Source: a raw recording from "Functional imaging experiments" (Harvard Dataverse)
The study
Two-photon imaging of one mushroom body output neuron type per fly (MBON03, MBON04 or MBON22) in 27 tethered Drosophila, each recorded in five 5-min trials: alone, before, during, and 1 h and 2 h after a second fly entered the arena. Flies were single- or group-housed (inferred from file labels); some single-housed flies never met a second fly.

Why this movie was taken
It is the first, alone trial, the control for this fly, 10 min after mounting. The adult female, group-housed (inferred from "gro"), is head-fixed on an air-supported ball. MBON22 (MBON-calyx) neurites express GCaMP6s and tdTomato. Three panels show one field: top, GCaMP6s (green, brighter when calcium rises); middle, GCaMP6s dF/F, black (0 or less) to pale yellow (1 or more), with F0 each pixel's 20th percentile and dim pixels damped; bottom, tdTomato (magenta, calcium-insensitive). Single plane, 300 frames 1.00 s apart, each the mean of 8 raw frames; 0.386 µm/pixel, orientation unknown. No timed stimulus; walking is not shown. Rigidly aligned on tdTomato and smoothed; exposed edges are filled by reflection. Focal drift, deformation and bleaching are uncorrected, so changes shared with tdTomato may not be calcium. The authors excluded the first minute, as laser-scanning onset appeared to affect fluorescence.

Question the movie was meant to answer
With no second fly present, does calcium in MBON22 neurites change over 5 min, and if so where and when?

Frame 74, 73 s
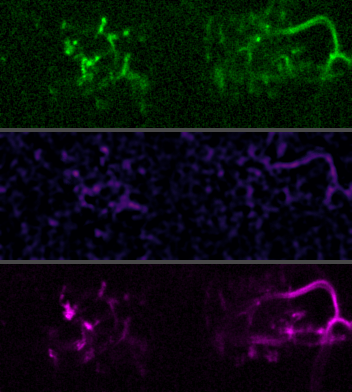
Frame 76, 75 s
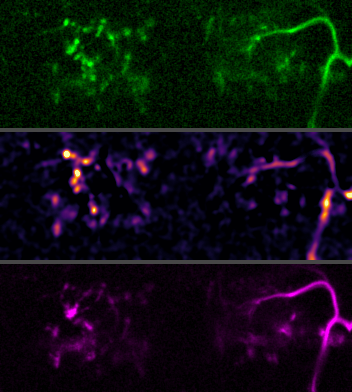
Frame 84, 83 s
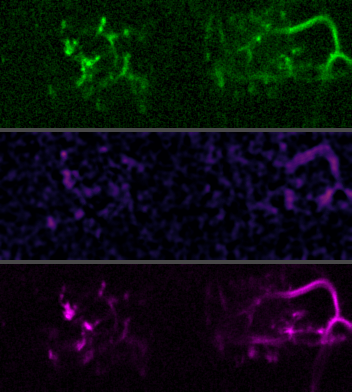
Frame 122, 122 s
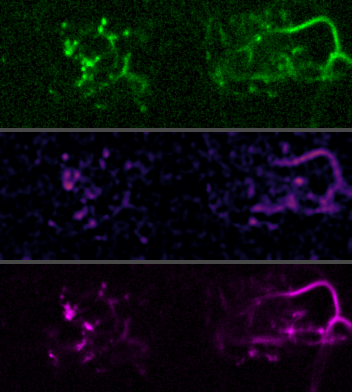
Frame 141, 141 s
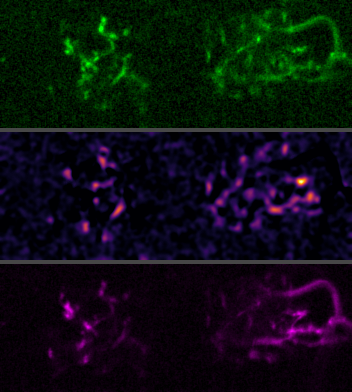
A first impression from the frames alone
Irregular spontaneous calcium waves, shared across the field without detectable lag, in a fly that is alone. By the notes' ratio measurements, GCaMP6s against tdTomato rises and falls repeatedly over several seconds, between about 0.75 and 1.2 times its median, with correlation near 0.9 between the two sides. Listed peaks (near 104, 120, 134 to 139, 163, 193, 215, 232 and 268 s) are often 15 to 30 s apart. The nearly constant ratio of the GCaMP6s-rich beads is an internal control against laser power or detector gain as the cause. Inference: shared input, changing internal state, or firing that invades the whole cell. The control is therefore not a quiet baseline, and a social response of similar size and duration could be mistaken for a chance wave.

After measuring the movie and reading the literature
One of two interwoven arbors fluctuates without company
In one fly with no companion, calcium rises and falls irregularly and in step on both sides of the imaged field, strongly in one of two intertwined sets of nerve branches and only faintly in the other.

Three things this report cannot test come first: which cells are labelled, what drives them, and whether other flies do the same. All five movies are one fly.

The first reader saw irregular calcium rises in a fly that is alone, shared across the field. The signal is real. In the tdTomato-rich processes the GCaMP6s to tdTomato ratio swings between about 0.7 and 1.3 of its median, while tdTomato on the right varies by only 3%. The two sides move together (r 0.91; 0.97 without focus terms) with no lag resolvable within about 0.1 s.

Focus is the obvious danger: the brain shifts in depth, and much of what flashes in the dF/F panel follows it. Predicting each region from the tdTomato image explains 85% of branch GCaMP but none of the tdTomato-rich ratio; frames with matching tdTomato images still differ, and both sides differ together.

Two parts of the first account change. These are not travelling or rhythmic waves: their timing is what slow random noise gives, and no rhythm appears in any of five trials. Nor is the signal shared by the whole field. It sits in one set of processes and, more weakly, the branch; the interwoven GCaMP-rich set follows with a slope of 0.06 against 0.8 to 1.1.

That contrast has limits. It is strong in three of five trials, weaker at 2 h and gone at 1 h, when the GCaMP-rich set varies as much as the other. I first read the 1 h trial as opposition. Masks fixed from this movie do not support that: r is -0.21, p 0.053, zero for fast changes, and largely one slow episode. In the other four trials the sets are weakly positively correlated (0.29 to 0.45). They are loosely coupled, neither independent nor opposed.

The likeliest reading, inferred, is one cell's ongoing activity spreading through its own branches. Whether the quieter set is another cell is about even. MBON-calyx terminals reach the crepine on both sides, so the two homologues are candidates; off-target expression and two compartments of one cell remain open.

Fluctuations are as large alone and before as during the second fly's entry, so the warning that the control is not a quiet baseline stands for this fly.

The nearest known result is spontaneous spiking in six other MBON types. What is left as new is modest: slow two-sided synchrony in MBON22-labelled processes, confined to one set. I did not find the source paper. A two-colour stack or single-cell labelling of the same driver would decide.

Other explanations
1. Focus or motion artefact as the whole cause, 3%. For: depth shifts dominate the branch and much of the dF/F panel. Against: cross-validated prediction fails only for this signal, matched tdTomato frames still differ, blank tdTomato map. A linear-quadratic model cannot exclude a small focal contribution.
2. Laser power, detector gain or background subtraction, 1%. Against: adjoining beads nearly flat, tdTomato CV 3%, same result with constant background or GCaMP alone.
3. Two compartments of one neuron, about 35%. For: one driver; branch slope intermediate (0.34) and apparently continuous with GCaMP-rich twigs; positive coupling in 4 of 5 trials. Against: each set spans both sides; 1 h trial.
4. Several coupled cells or shared input behind the left-right match, about 15-20%. One-second sampling cannot separate this from spread within one cell.
5. One set is off-target driver expression: a sub-case of the two-cell reading, about 25%; untested.
6. Walking, grooming or internal state as driver: open. The only proxy, tdTomato image change, is weakly negative (r about -0.2 at -1 to -2 s).

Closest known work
Nearest: PMC11525173 (opened by passages): voltage imaging shows variable spontaneous spiking and bursting in six MBON types, with spikes back-propagating from axon into dendrite. Same: spontaneous MBON activity that spreads through the cell. Differs: MBON22 not among the types, spikes rather than slow calcium, and the passages give no two-sided comparison. Left as new: slow two-sided synchrony in MBON22-labelled processes and its confinement to one set.
PMC10168698 (opened by passages): brain-wide activity follows spontaneous walking. Differs: no MBON22 result in the passages; no behaviour here.
PMC7606933 (opened by passages): bumblebee mushroom body extrinsic neurons follow behavioural state. Differs: other species, extracellular units.
PMC4273437 (opened): MBON-calyx anatomy; dendrites in calyx, pedunculus and lateral horn, bilateral crepine terminals. No activity in what was read.
PMC4273436 (opened by passages): lists one MBON-calyx; no activity of it in the passages.
PMC7909955 (opened by passages): connectome. PMC10945696 (opened): no match for MBON22 or calyx.

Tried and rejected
Opposition of the two sets at 1 h: found with masks redrawn per trial (-0.23 to -0.44), not upheld with fixed masks (cross-pairs -0.10 to -0.27; -0.23 to 0.00 with GCaMP alone). Full independence of the two sets: rejected, weak positive coupling in 4 of 5 trials. Rhythm: none in 5 of 5 trials, p 0.10-0.98. Travelling wave: subregion lags -0.02 to +0.05 s. Focus as cause: rejected. Branch identity: arch and fork follow the tdTomato-rich set in 4 of 4 trials tested, the far tip follows the GCaMP-rich set at 1 h, and the lower branch could not be assigned. Social effect: fluctuation SD 0.154 alone, 0.217 before, 0.185 during, 0.107 at 1 h, 0.106 at 2 h, so no clear rise when the second fly entered; one fly, drifting plane. Repeated frames: none, in 5 of 5 movies; saturation about 0.1% of pixels.
Could processing have made it? Single plane, no projection; the 8-frame mean and smoothing limit lag resolution but cannot create a GCaMP-only change; alignment uses tdTomato; masks stop short of the reflected right edge (x < 335).

